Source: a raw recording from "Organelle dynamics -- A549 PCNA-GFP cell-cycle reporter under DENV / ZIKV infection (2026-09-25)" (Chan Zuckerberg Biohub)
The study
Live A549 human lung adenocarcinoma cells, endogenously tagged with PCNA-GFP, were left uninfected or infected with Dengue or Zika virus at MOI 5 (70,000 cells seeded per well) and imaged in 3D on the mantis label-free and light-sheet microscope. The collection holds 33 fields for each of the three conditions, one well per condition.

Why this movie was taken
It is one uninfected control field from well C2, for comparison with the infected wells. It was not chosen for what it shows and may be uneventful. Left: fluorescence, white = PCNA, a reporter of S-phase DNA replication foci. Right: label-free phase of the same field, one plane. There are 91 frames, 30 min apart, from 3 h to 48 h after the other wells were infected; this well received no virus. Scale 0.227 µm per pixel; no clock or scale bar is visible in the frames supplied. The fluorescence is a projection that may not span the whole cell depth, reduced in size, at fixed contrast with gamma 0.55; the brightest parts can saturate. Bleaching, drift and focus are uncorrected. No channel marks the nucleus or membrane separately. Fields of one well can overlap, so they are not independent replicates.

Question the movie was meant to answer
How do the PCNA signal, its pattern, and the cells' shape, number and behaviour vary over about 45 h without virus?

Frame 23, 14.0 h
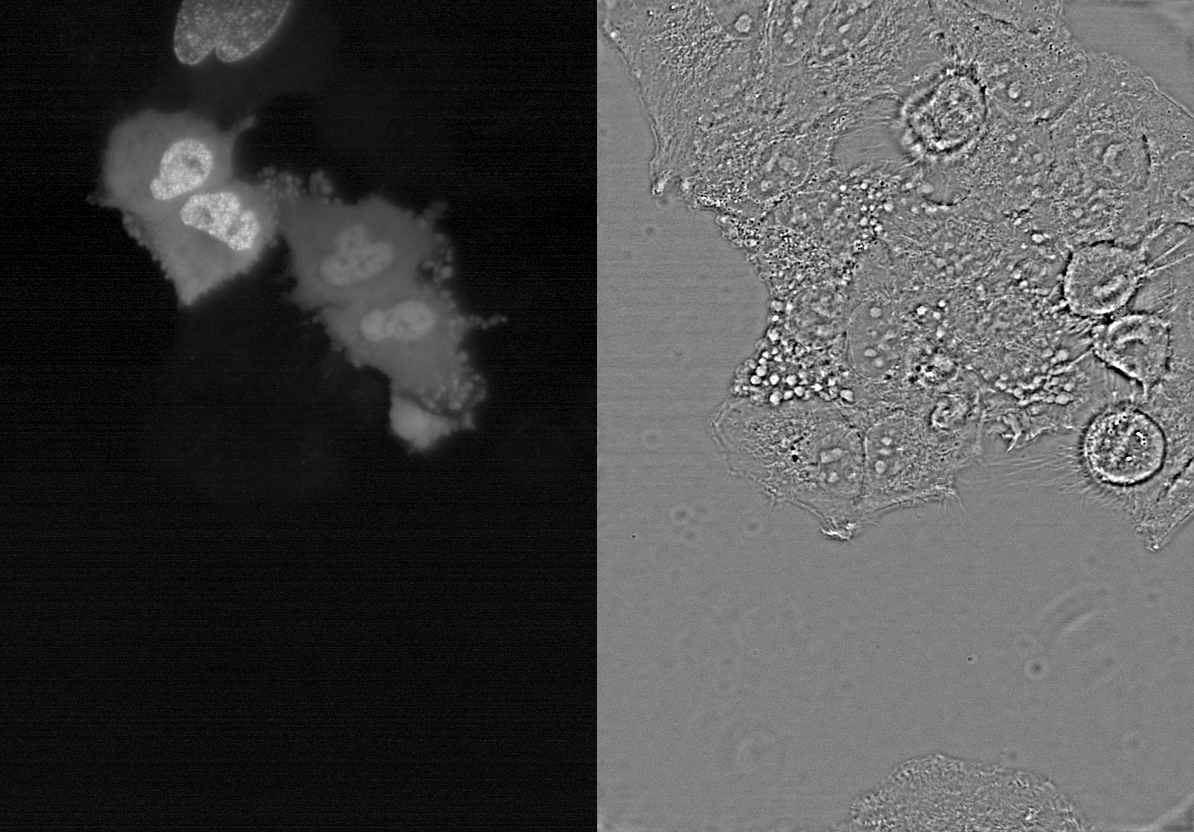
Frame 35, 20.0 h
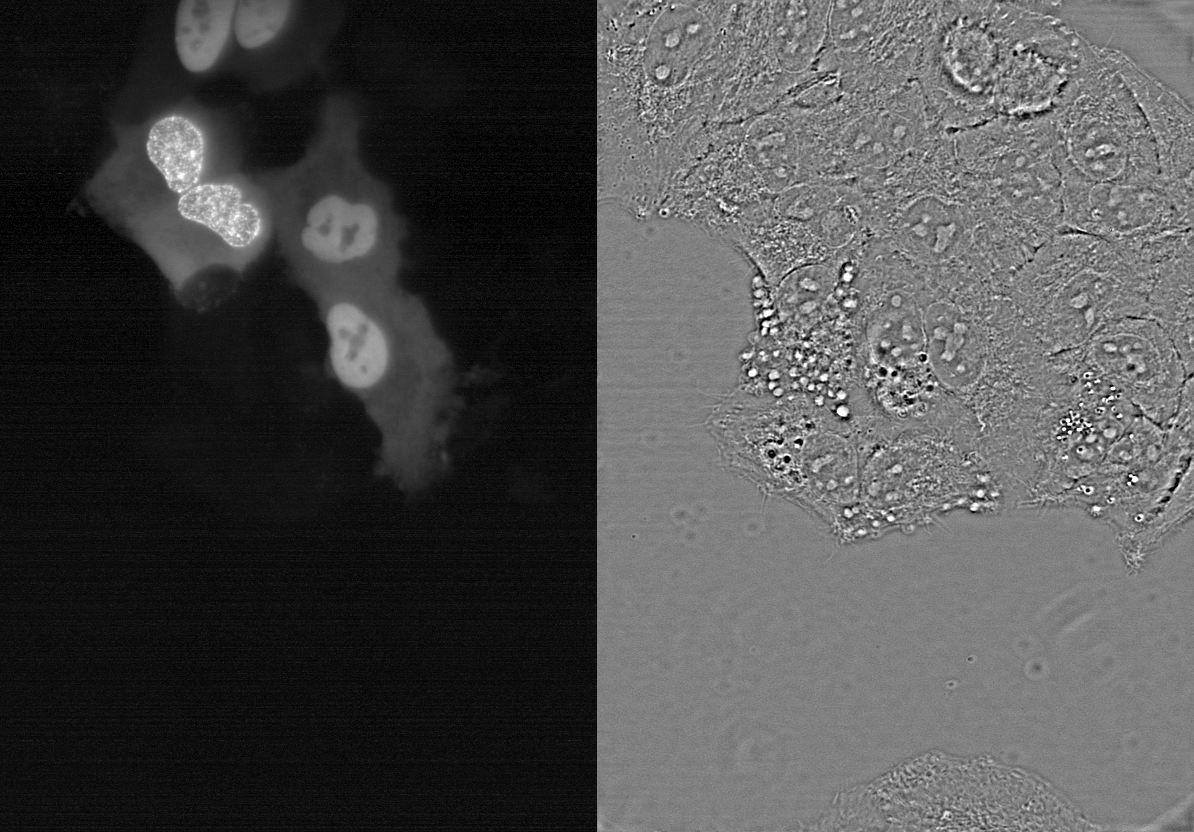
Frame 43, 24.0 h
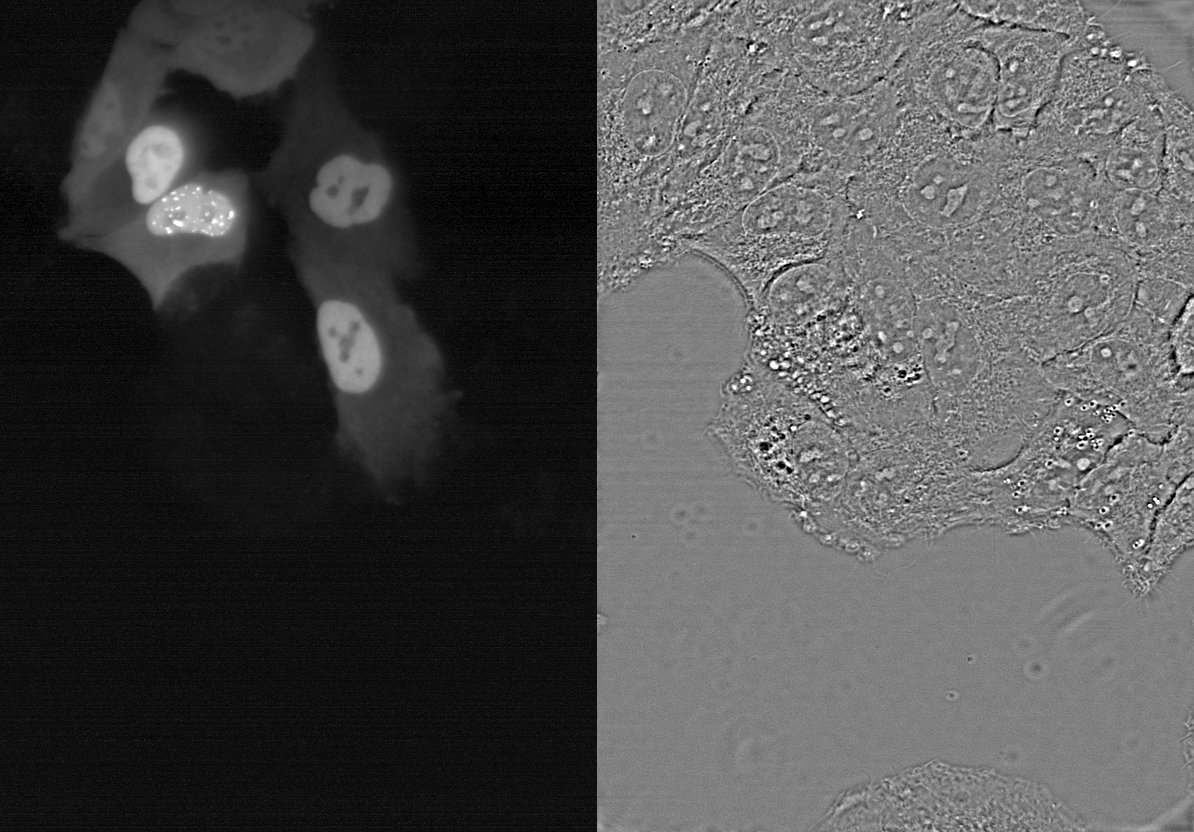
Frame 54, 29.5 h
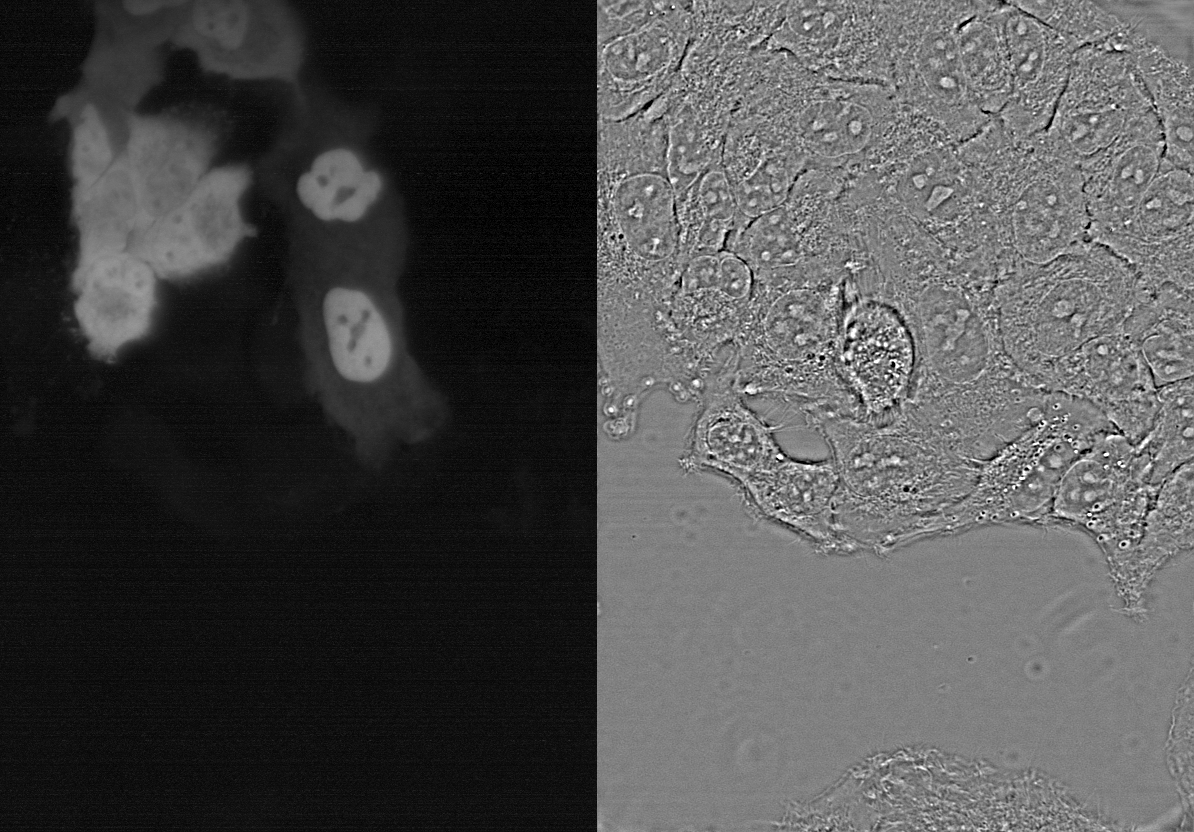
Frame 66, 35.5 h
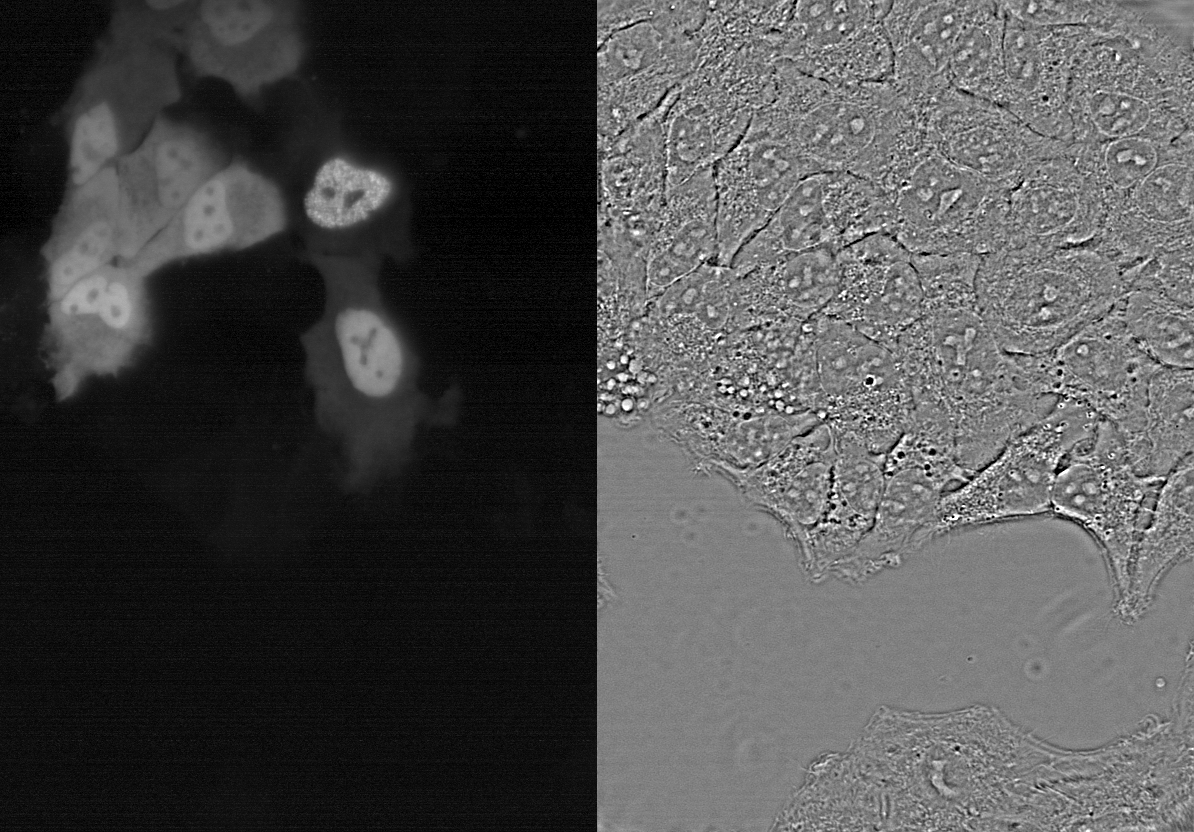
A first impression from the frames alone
Every labelled cell born during imaging has a long G1, while PCNA-dim neighbours keep dividing. Seen: the sisters born by 13.5 h start foci only at about 32 and 40.5 h. The four daughters born by 26 h have none by 48 h. An elongated labelled cell beside them and a cell near the top, probably daughters of the upper pair that divided around 22 h, also stay smooth to 48 h. So the slowdown seems to span three labelled families, not one. Seen: PCNA-dim cells in the same sheet divide at 28.5-31, 37 and 41 h. Known: A549 cells have wild-type p53, so mild DNA damage can extend G1 through p21. Inference: cumulative excitation of GFP, a partly impaired tagged clamp, or inherited replication stress may slow labelled cells selectively, which would bias a PCNA-based control. Against this, the notes report another field of this well with daughters that began S about 8 h after birth.

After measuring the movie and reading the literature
Long G1 in one field, not label-specific
In this uninfected field all eight followable glowing cells born during filming went at least 18 hours without starting to copy their DNA, but in four other fields 25 of the 42 glowing newborns watched long enough started within 11 hours, so the glowing tag does not delay every cell that carries it; why this field is slow was not tested.

First, what could not be tested: no movie here reports p21, damage, light dose or the G1 of untagged cells, and all controls opened come from one well. Cause is therefore inference throughout.

The first reader saw something real. In the main field 8 of 8 followable labelled births, from 4 mothers, spent at least 18 h without S phase. Two sisters born at 13.5 h began foci at 32 and 40.5 h; four daughters born by 26 h and two followable daughters of the upper pair, born near 22.5 h, stayed smooth to the end. The foci index leaps from about 7% to 19% at the sisters' S onset. Smooth nuclei are as sharp as those in other fields, so neither focus nor projection readily explains it.

The contrast with dim neighbours is not established. A labelled pair newborn at the first frame entered S at 11-12 h and divided by 26 h; dim cells born at 3.5-6 h apparently divided at 28.5-31 h. Later dim divisions occur, but their birth times and S entry are unknown.

Nor does the rule extend to labelled cells elsewhere. In four other fields 56 labelled births gave 29 S entries, with 27 censored. Of 42 births followed at least 11 h, 25 entered S by then; with 18 h of follow-up only 3 of 27 were as slow as main's eight. At least ten labelled cells completed a birth-to-division cycle in about 22-30 h. A tag or light effect that slows every labelled cell is not compatible with this.

Measurements also cut against a neat replacement. Later births look slower elsewhere too (7 of 21 against 18 of 21 by 11 h; p 0.045 per mother), but this rests on censored cells, since observed medians barely differ. Main's excess is p 0.10 per mother and disappears among late births (0.42). Main is the least covered field yet slowest, and local coverage does not predict G1. Brightness trends positive without significance. Crowding, medium, light and lineage therefore remain unresolved contributors.

The nearest known result is PMC5364389: in unperturbed PCNA-tagged RPE1 cells 21% arrest after mitosis with high p21, and sister G1 lengths correlate. What is left here is another instance in A549, not a principle. The record reports no cell-cycle result. The practical lesson is modest: one field holds few families, so control-versus-infected comparisons should use mothers as units and match birth time.

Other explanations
1. Crowding, ageing medium or another time-dependent cause: about 45% as a contributor; cause untested. For: late births slower; other fields become 99-100% covered. Against: main is the least covered field yet slowest (0.54 to 0.85); local coverage within 34 µm is 0.92-1.0 round both fast and slow cells and does not predict G1 (rho 0.03, p 0.89, n 27; the measure is saturated, so true density stays unmeasured); some late births are fast (4.75 and 7.75 h, field 0087).
2. Lineage-inherited damage with p21: about 40% as a contributor. For: sister similarity and known biology. Against: sisters can differ by 14 h. No marker.
3. Cumulative GFP excitation as a selective slowing: about 10%. For: later births have had more light, and the brightness trend is positive. Against: that trend is not significant (rho 0.26, p 0.19, n 28; 0.18, p 0.43 without main; some brightness values taken late); field 0354 sisters at 0.32-0.37 have G1 4.5-5 h. Light and time are not separable here.
4. Impaired tagged clamp: under 5% as a general cause; many labelled cells replicate and divide.
5. Tracking, focus or projection artefact: under 3%.
6. Chance clustering of four mothers: open (p 0.10).

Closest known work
PMC5364389 (opened by passages), nearest: unperturbed RPE1 cells with endogenous mRuby-PCNA; 21% (47/219) of G1 cells enter a p21-high arrest (G1 over 600 min), sister G1 lengths correlate (R 0.53), linked to damage in the mother's S phase. Same: variable, sister-correlated G1 in PCNA-tagged cells. Differs: cell line, p21 measured. Left as new: only this A549 instance, with a field of 4 mothers all giving slow daughters; no new principle.
PMC5464964 (opened by passages): endogenous PCNA scores G1 and quiescence; PCNA falls on contact inhibition in non-transformed cells, not HeLa. Here the tracked smooth nuclei mostly keep their signal, which does not by itself decide quiescence.
PMC11947467 (opened by passages): model with FUCCI data in which epithelial density lengthens G1 and S/G2/M; not A549.
PMC10620154, PMC12738901 (not opened; abstracts): excitation light prolongs mitosis or alters division timing; neither abstract describes label-selective G1 lengthening.
PMC10359942 (not opened; abstract): glucose loss gives quiescent daughters through maternal p21.

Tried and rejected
Bleaching, saturation and defocus as causes. Brightness and local coverage as predictors: neither significant, the latter saturated. Whole-field coverage as reason for main being slowest: wrong direction. Boosted fluorescence for dim-cell S phase: integer gain wrapped bright areas; dim cells showed no nuclear foci. Automatic tracks swapped in clusters and at divisions (main first-pair seeds share one track, as do field 0087 X1 and Z1; two field 0354 seeds failed; its A_d1 track joins A1), so times were read by eye, checked by the index where a clean track existed. Per-cell log-rank is inflated by paired sisters, hence per-mother permutation. An earlier draft gave completed cycles as 22-24 h; the sheets show 22-30 h.

